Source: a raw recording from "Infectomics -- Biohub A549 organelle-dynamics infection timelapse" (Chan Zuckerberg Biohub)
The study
A collection of live 3D timelapses of A549 human lung adenocarcinoma cells carrying fluorescent reporters, made to follow organelles with and without flavivirus infection. With this marker, 45 fields were filmed with Zika virus at MOI 5 and 9 uninfected. Fields of one well can overlap, so they are not independent replicates.

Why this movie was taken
It is one of the Zika fields (MOI 5), not chosen for what it shows. Left: light-sheet fluorescence, green = SEC61B (endoplasmic reticulum), magenta = pAL17 (viral infection reporter). From general knowledge, not the record, such sensors are anchored in the ER and move into the nucleus once cut by the viral protease. Right: label-free phase of the same field, one plane. 57 frames, 30 min apart, about 5 to 33 h after infection (from the archive's 'hours post perturbation'); 0.260 µm per pixel. Fluorescence is a projection that may not span the full cell depth, with gamma 0.7 and fixed contrast; the brightest parts can saturate. Frame 9 is empty (black) and frame 2 lacks phase. Bleaching, drift and focus are uncorrected.

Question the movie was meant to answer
Do the ER marker, the infection reporter and the cells' shape change over this period, and if so when and in which cells?

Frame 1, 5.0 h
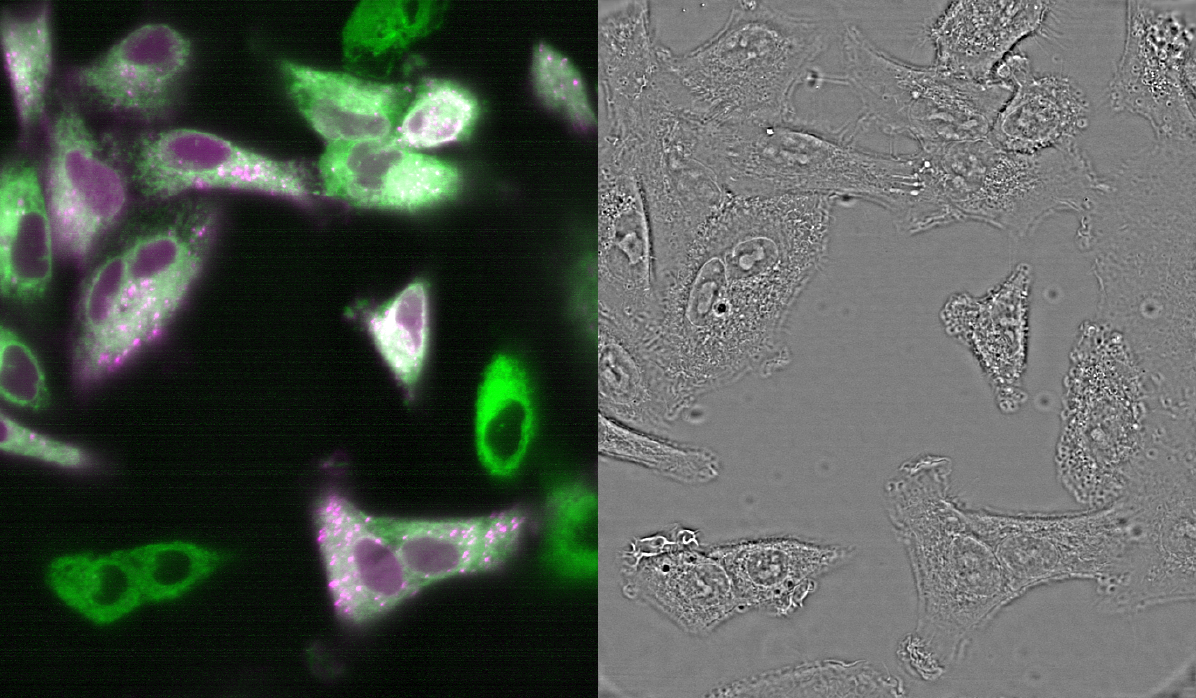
These A549 lung epithelial cells carry SEC61B, a subunit of the ER translocon, so the marker traces the membrane where secretory and membrane proteins enter the ER. Zika depends on the same membrane: in other studies its polyprotein is made and cut there, and the virus folds ER into replication compartments, often beside the nucleus. The pAL17 sensor probably sits on the ER until the viral NS2B-NS3 protease releases it to the nucleus. The movie therefore asks whether ER reorganisation, sensor release and shape change occur in the same cells, and in what order.

At 5 h the ER looks largely ordinary, filling the cytoplasm, thinning toward the edges and outlining dark-centred nuclei. Most cells are attached and spread, with clear nucleoli in phase, though a few are compact or granular. Reporter levels differ greatly: several cells show SEC61B but little or no pAL17, so they could not report infection well. Sensor-positive cells hold it in the ER-rich cytoplasm, in bright puncta (perhaps lysosomes or aggregates), and already moderately in some nuclei. That nuclear signal is probably baseline leak or uncleaved-sensor background, since little protease is expected this early, but early cleavage cannot be excluded. A later rise within each nucleus relative to its own cytoplasm will be the informative change.

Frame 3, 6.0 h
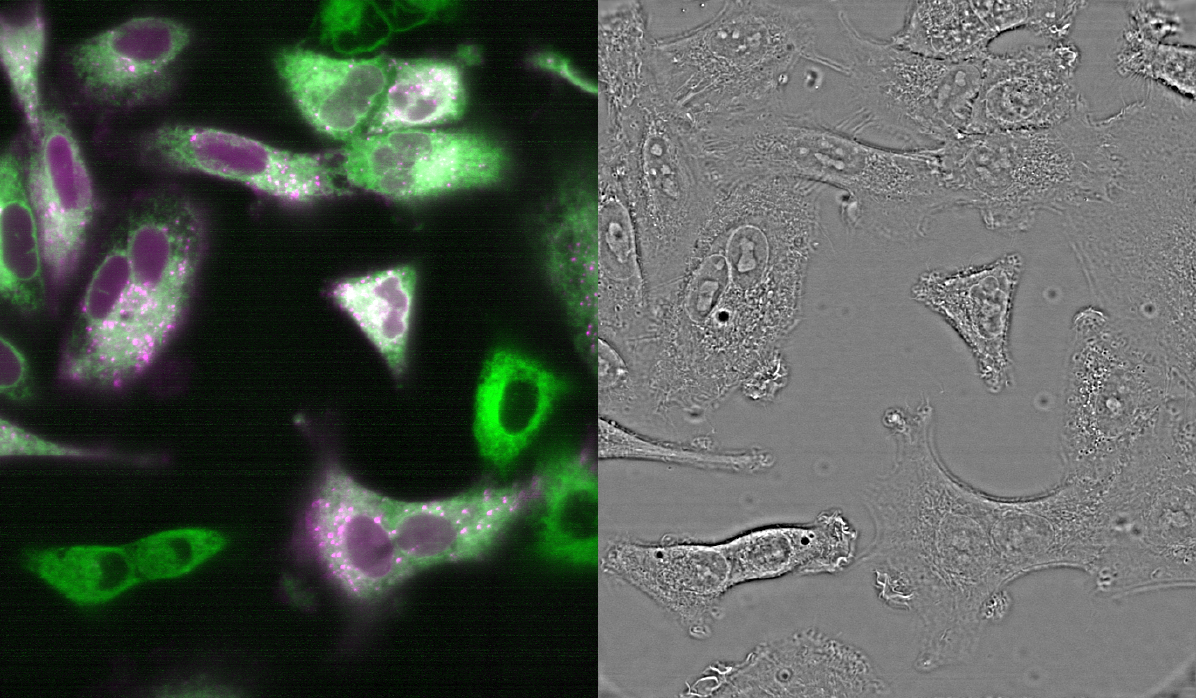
The cells are mainly crawling and respreading, which uninfected A549 cells also do, so these shape changes alone do not point to Zika. The two-nucleus cell or pair low in the field pulls its free edge into a smooth concave arc between its attached ends, as contractile actin typically does. The SEC61B-only cell above it broadens, and the pAL17-negative pair elongates with a ruffled end.

The clearest internal change is in the small triangular cell. Its nucleus goes from a fairly smooth oval to indented and then lobed, beside a dense mass of SEC61B and pAL17. Its bright neighbour in the upper cluster also has a lobed nucleus by 6 h. Crowded perinuclear membrane may be pressing on these nuclei, through early viral remodelling, a centrosome-Golgi cluster, high reporter expression or cell tension. A cell in the upper cluster already had such an indentation at 5 h.

Some nuclei in the left-hand cells look slightly richer in pAL17, but they also changed shape, and puncta and cytoplasmic signal persist, so sensor release is not established.

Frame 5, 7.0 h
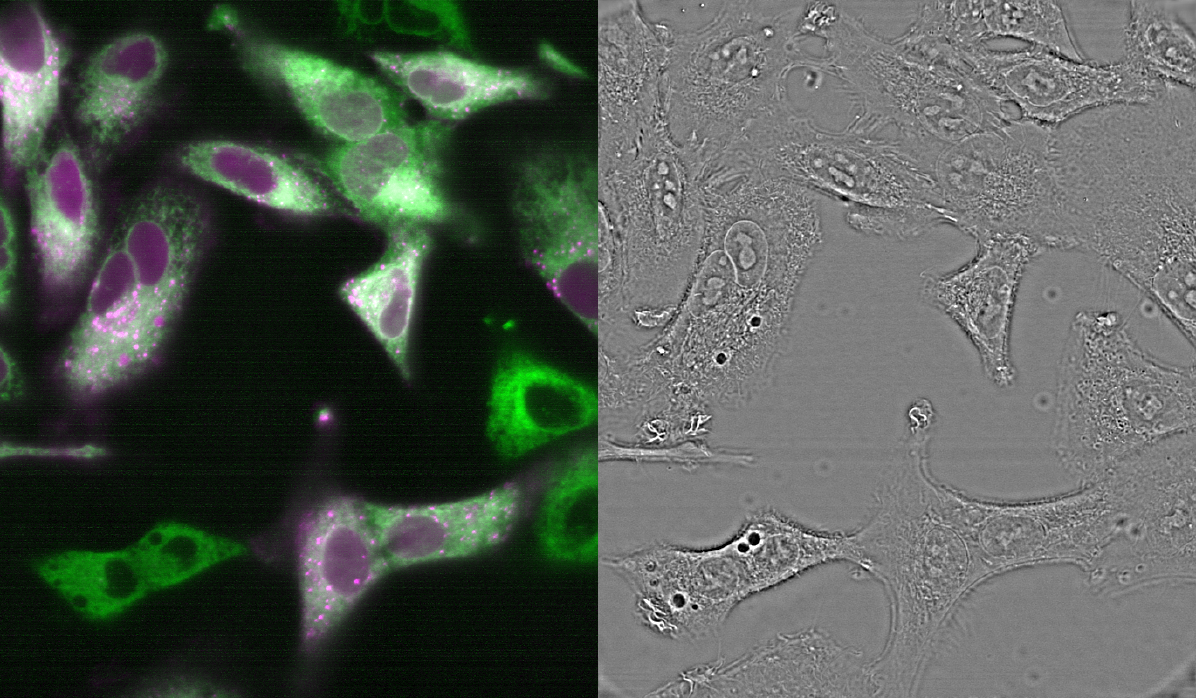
The cells are still crawling and respreading, and the nuclear lobing proves largely reversible, which weakens viral membrane pressure as its explanation. The bright upper-cluster cell elongates and its nucleus becomes smoother; its two neighbours' indented nuclei also round out. One of these neighbours keeps a dense SEC61B mass beside its nucleus, so crowded ER alone need not deform it. The small triangular cell's nucleus loses much of its lobing as the cell extends a protrusion to the cluster. Changing cytoskeletal tension probably reshaped these nuclei, and spreading may also explain the dimmer ER.

The low two-nucleus body now shows a boundary between its halves, favouring two cells. Its retracting edge leaves a thin stalk with a sensor-rich tip. In the SEC61B-only pair, round bodies that exclude the ER become prominent, probably macropinosomes near the ruffling end, though lipid droplets are possible.

Nuclear pAL17 shows no clear sustained gain over cytoplasm, and puncta persist, so protease activity remains unproven.

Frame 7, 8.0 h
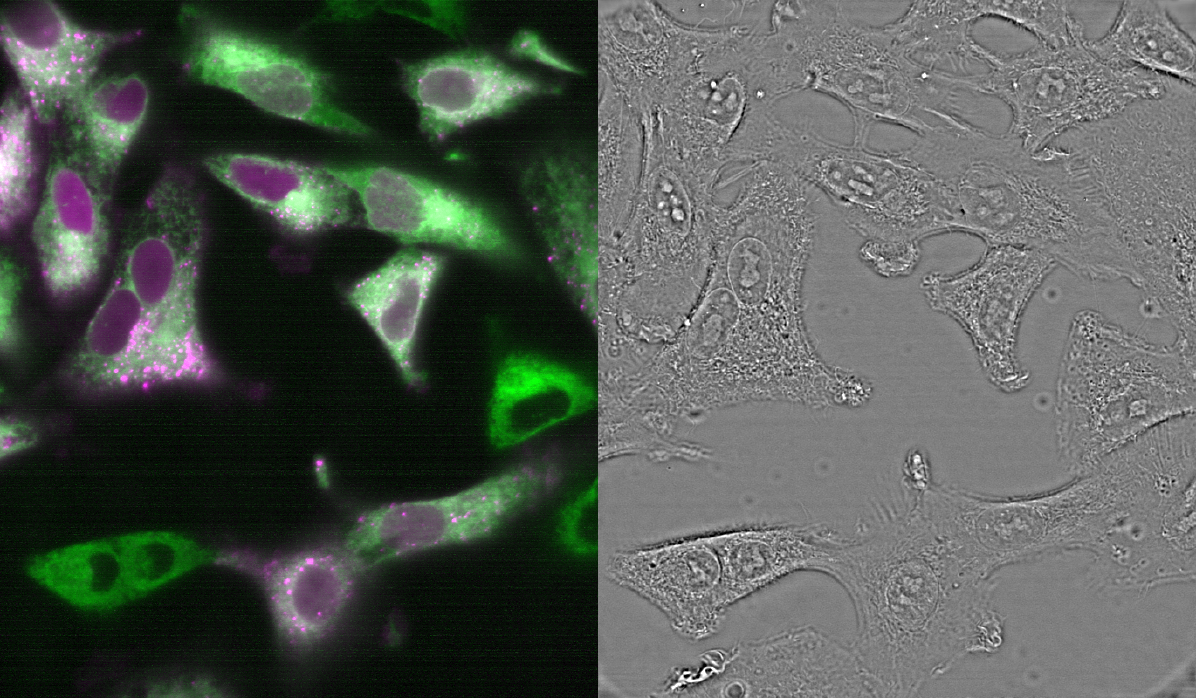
The cells are still mainly migrating, with a few trading contact for spreading. The left-hand two-nucleus cell pushes out a ruffled edge, then flattens into a fan whose ER opens into a visible network on its thin side, while its pAL17 puncta gather between nuclei and advancing edge. In the low pair, one ER body compacts as the other stretches away, further supporting two cells. The upper cluster's two large cells also separate.

The large round bodies in the SEC61B-only pair vanish, as do similar ones in the fan-shaped cell. Loss within an hour fits macropinosomes shrinking or emptying better than lipid droplets. In the latter cell, they carried some pAL17 signal, hinting that they exchange contents with puncta of the endolysosomal system.

One candidate for viral remodelling deserves following: the spindle cell beside the upper cluster concentrates SEC61B into a compact mass against an indented nucleus. A centrosomal ER cluster could look the same, and nuclear pAL17 shows no clear matching rise.

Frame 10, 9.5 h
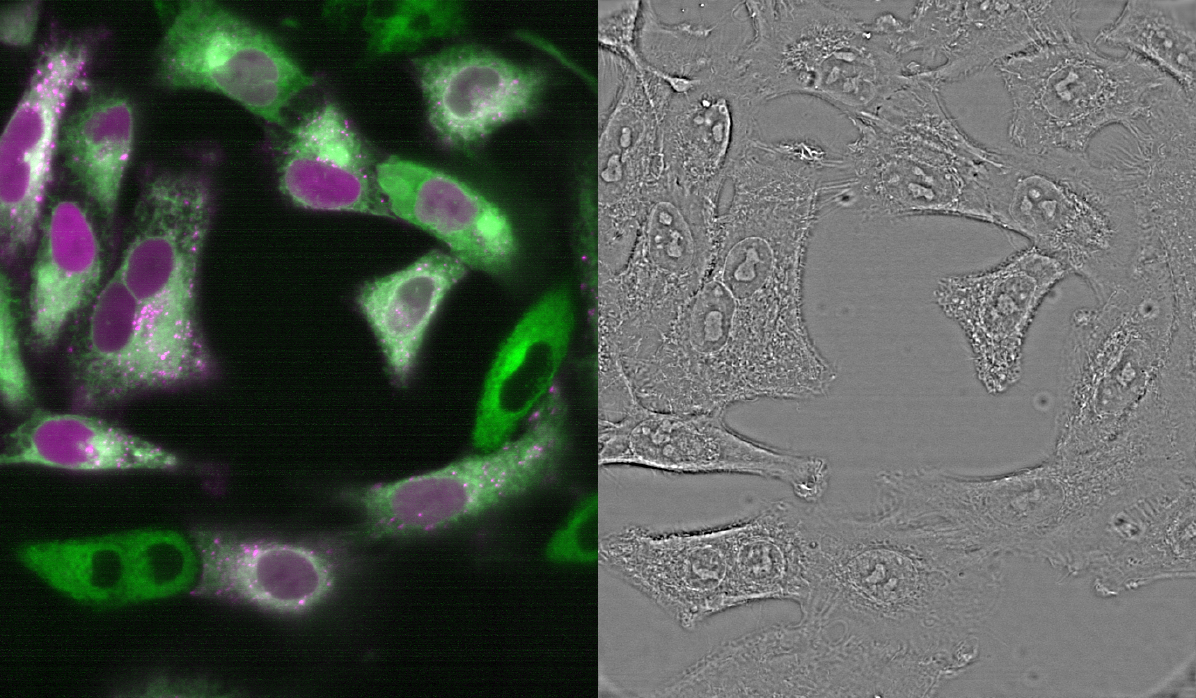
The upper-cluster cells reposition their nuclei and ER as they move, and nuclear pAL17 is starting to rise. The spindle cell turns and broadens. Its dense SEC61B mass persists and stays beside the nucleus, which becomes a smooth oval, so the mass need not cause the indentation. Moving with the nucleus fits a centrosome-linked ER cluster as well as early viral remodelling. Its right-hand neighbour shortens and gathers SEC61B into a bright mass at one end, making it a second candidate.

The spindle cell's nucleus and that of the elongated left-hand cell become richer in pAL17; in the latter, the nuclear excess over cytoplasm goes from about 2.5-fold to 4-fold between 8 and 9.5 h. Neither nucleus shrinks, so compaction does not explain the gain. Protease release fits, although less overlapping ER could contribute and cytoplasmic puncta remain.

The fan-shaped cell loses its ruffled corner, and its puncta shift from the margin toward the nuclei, probably endolysosomes carried inward as protrusion stops. The low pair now separates, confirming two cells, and the ruffled stalk is gone. Another sensor-positive cell migrates in from the left behind a ruffled process.

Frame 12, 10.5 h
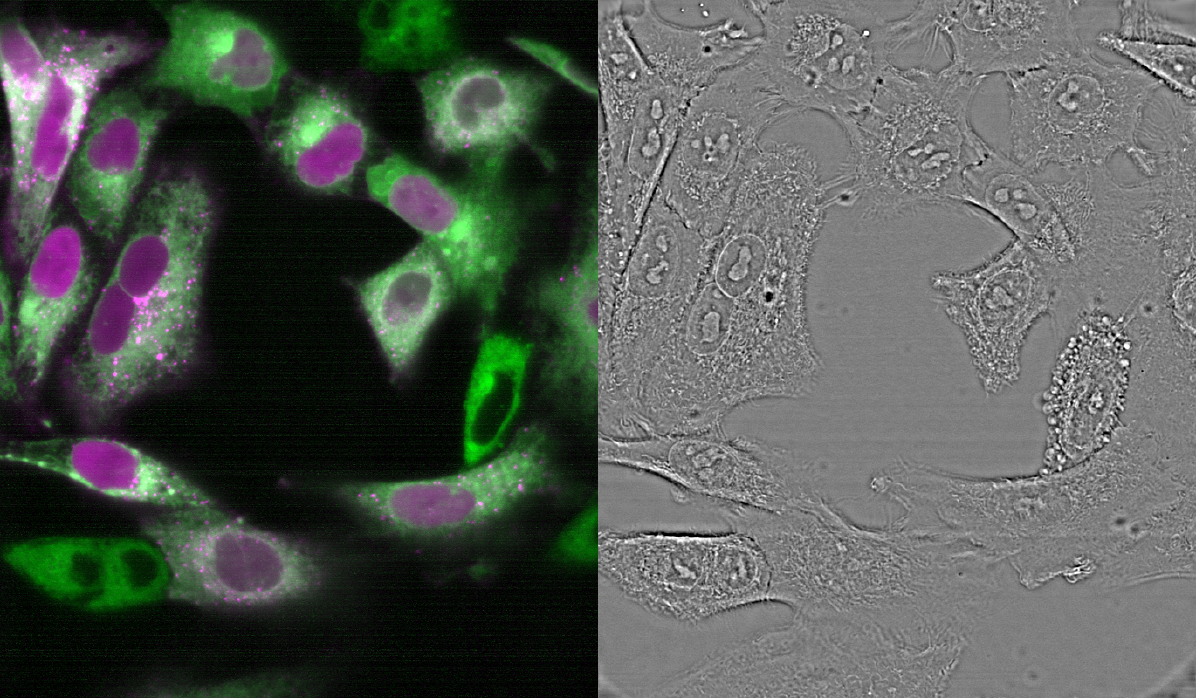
The clearest event is the SEC61B-only spindle cell near the right side contracting and blebbing. Its margin draws in with a few beads at 10 h, and by 10.5 h round protrusions surround it while its ER shrinks into a narrower, brighter body. Such blebs usually form when actomyosin pressure pushes out membrane weakly held by cortex. Early apoptosis, loss of adhesion or a transient contraction could explain it; the still-outlined nucleus with visible nucleoli argues against mitosis beyond early prophase. Without pAL17, this cell cannot show whether virus is involved.

The ER candidates diverge. The spindle cell of the upper cluster becomes compact, and its nucleus indents again beside the persistent SEC61B mass, whereas its right-hand neighbour's mass loosens as ER spreads, weakening that candidate.

In the two-nucleus fan cell, sensor puncta gather beside the nuclear junction, probably by transport toward the centrosome. The nuclear pAL17 gain continues slowly: in the right-hand cell of the former low pair the nucleus itself brightens by about a quarter from 9.5 h and now stands about 2.5-fold above its cytoplasm, and the upper cluster's right-hand neighbour goes from about 2-fold to 3-fold. This fits early cleavage, though import of leaked sensor could do the same.

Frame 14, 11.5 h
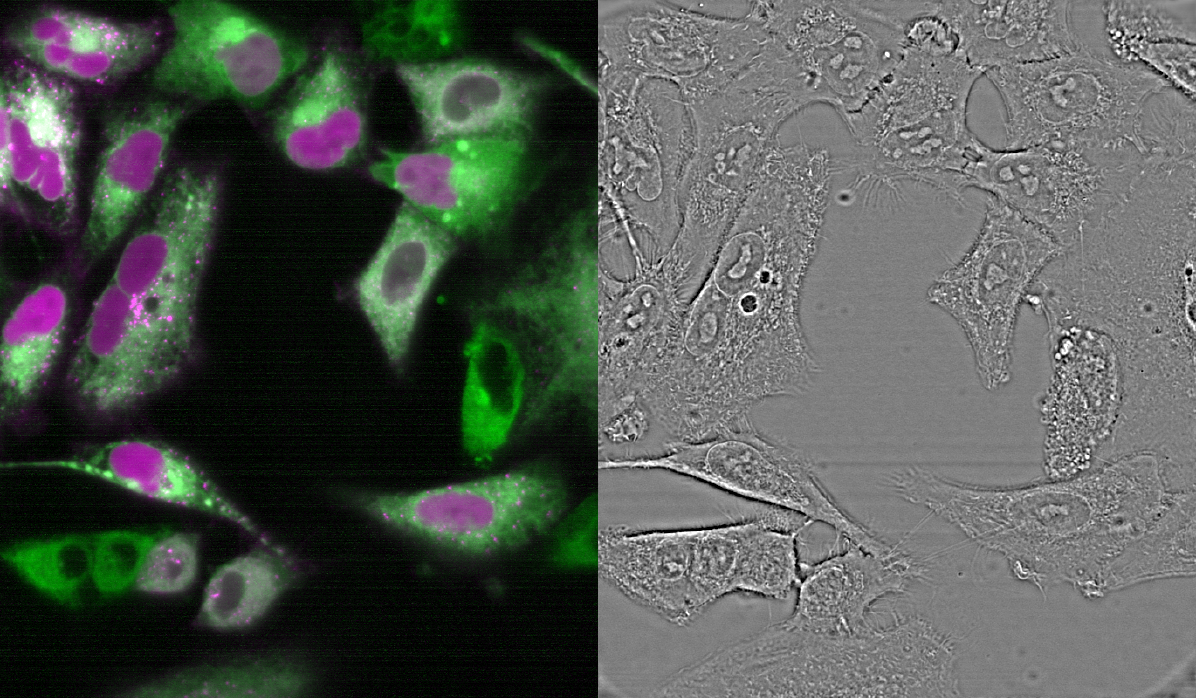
The pAL17-positive cell beside the SEC61B-only pair divides. Flat at 10.5 h, it contracts by 11 h onto retraction fibres with an irregular ER-free centre, then becomes two smaller cells, each with its own nucleus. Both nuclei carry less pAL17 than the parent's, probably because envelope breakdown mixed the sensor into the cytoplasm. This cell was still cycling, and division itself can reset the readout.

The two brightest upper-left cells pull in from elongated to compact shapes, and their nuclei become deeply lobed; one lies against a dense SEC61B and pAL17 mass. Viral remodelling or lost tension could do this, so persistence is the test.

In the two-nucleus cell, small vacuoles enlarge into ER-excluding bodies amid the clustered puncta, suggesting endolysosomal fusion or swelling. The blebbing cell loses most small blebs and keeps an intact nucleus, which weakens rapid apoptosis. Nuclear pAL17 keeps rising in cells that have not divided: in the right-hand cell of the former low pair the nucleus brightens by roughly another quarter within the hour, without shrinking much. Compaction is therefore a poor explanation there, and sensor release becomes more likely.

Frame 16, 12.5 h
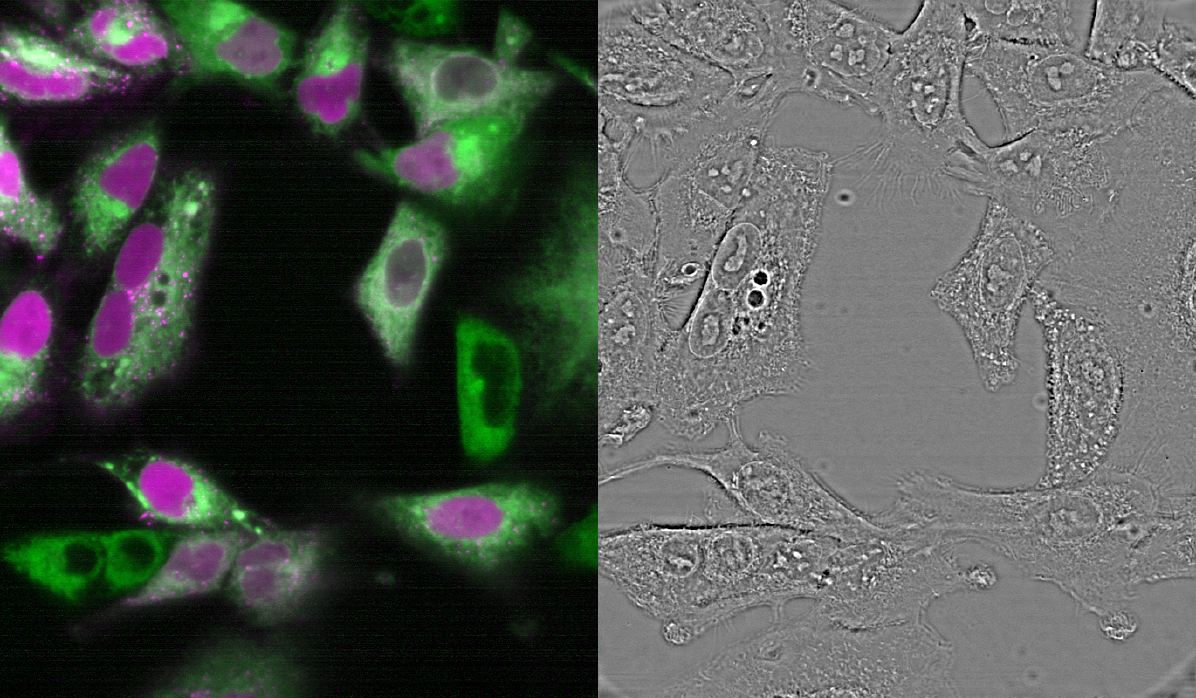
The two daughter cells respread and refill their nuclei with pAL17. Just after division their nuclei were dimmer than the cytoplasm; by 12 h they are brightening, and by 12.5 h they stand out above it. This speed fits rebuilt nuclei re-importing sensor that mixed into the cytoplasm during mitosis. It suggests that a mobile, import-competent pool already existed, from leak or earlier cleavage, so the rise alone does not show new protease activity. One daughter's nucleus is now lobed or cleft.

The blebbing SEC61B-only cell recovers: it elongates, re-smooths its ER margin and keeps its nucleus, so the contraction was transient rather than apoptosis.

The bright upper-left cell stretches again and its lobed nucleus lengthens and smooths, although dense ER stays alongside, favouring tension over viral pressure. In the two-nucleus cell, the vacuoles persist while pAL17 puncta disperse from the nuclear junction, and SEC61B gathers into bright bodies near both ends, possibly local ER aggregation or remodelling. Undivided cells offer cleaner evidence of release than the daughters: the two-nucleus cell's pAL17 is now about twofold higher in the nuclei than in the cytoplasm, from parity at 5 h, and that of the right-hand cell of the former low pair nearly fourfold.

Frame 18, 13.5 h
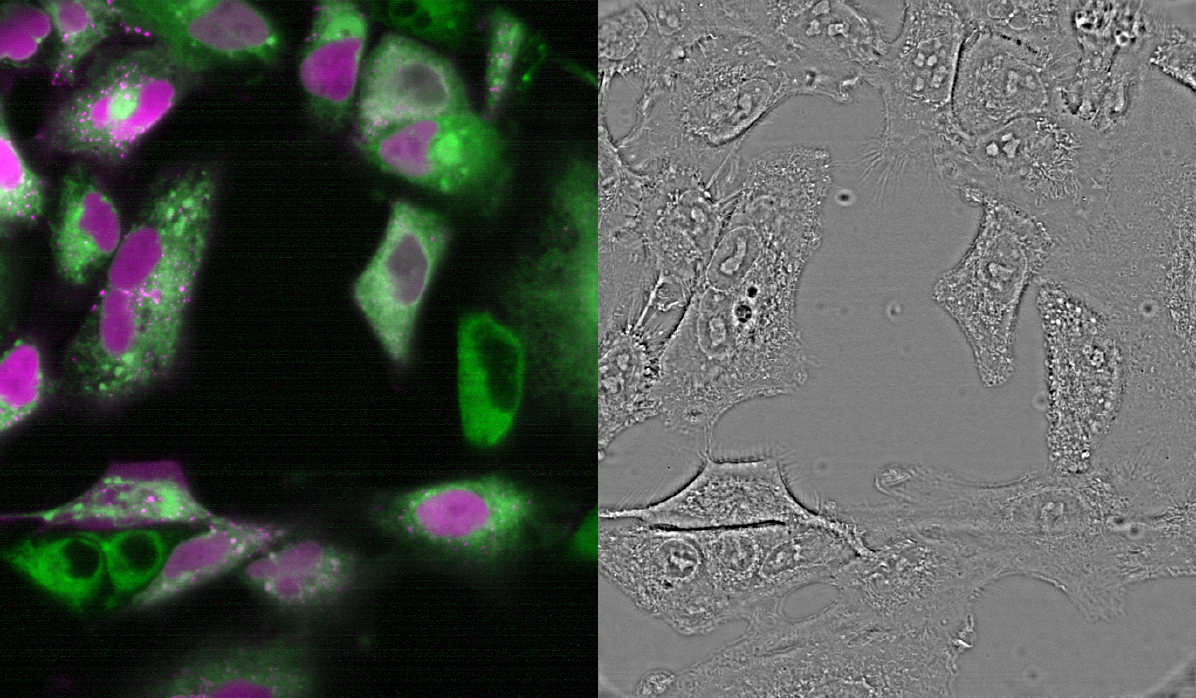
The sensor-positive cell that had migrated in from the left, above the SEC61B-only pair, appears to be entering mitosis. It still has a bright, well-defined nucleus at 13 h. By 13.5 h it has pulled into a taut, concave-sided body anchored at its corners, no nucleus can be made out, and pAL17 spreads through the cell, including an ER-poor margin. Nuclear-envelope breakdown would mix the sensor this way, though envelope rupture remains possible until daughters appear. A signal beyond the ER suggests that part of the sensor is soluble, by leak or cleavage.

In the two-nucleus cell the vacuoles shrink while pAL17 puncta regroup at the nuclear junction, so the swelling was reversible. The bright SEC61B bodies near both ends persist and look more numerous, favouring sustained local ER reorganisation, viral or from overexpression.

A bright upper-left nucleus now wraps around a dense SEC61B mass, and an upper-cluster cell compacts its ER as it contracts. The right-hand cell of the former low pair, still in interphase, takes its nuclear pAL17 to about five times its cytoplasm; the nucleus has nearly doubled in brightness since 9.5 h at similar area, as expected if released sensor is being imported.

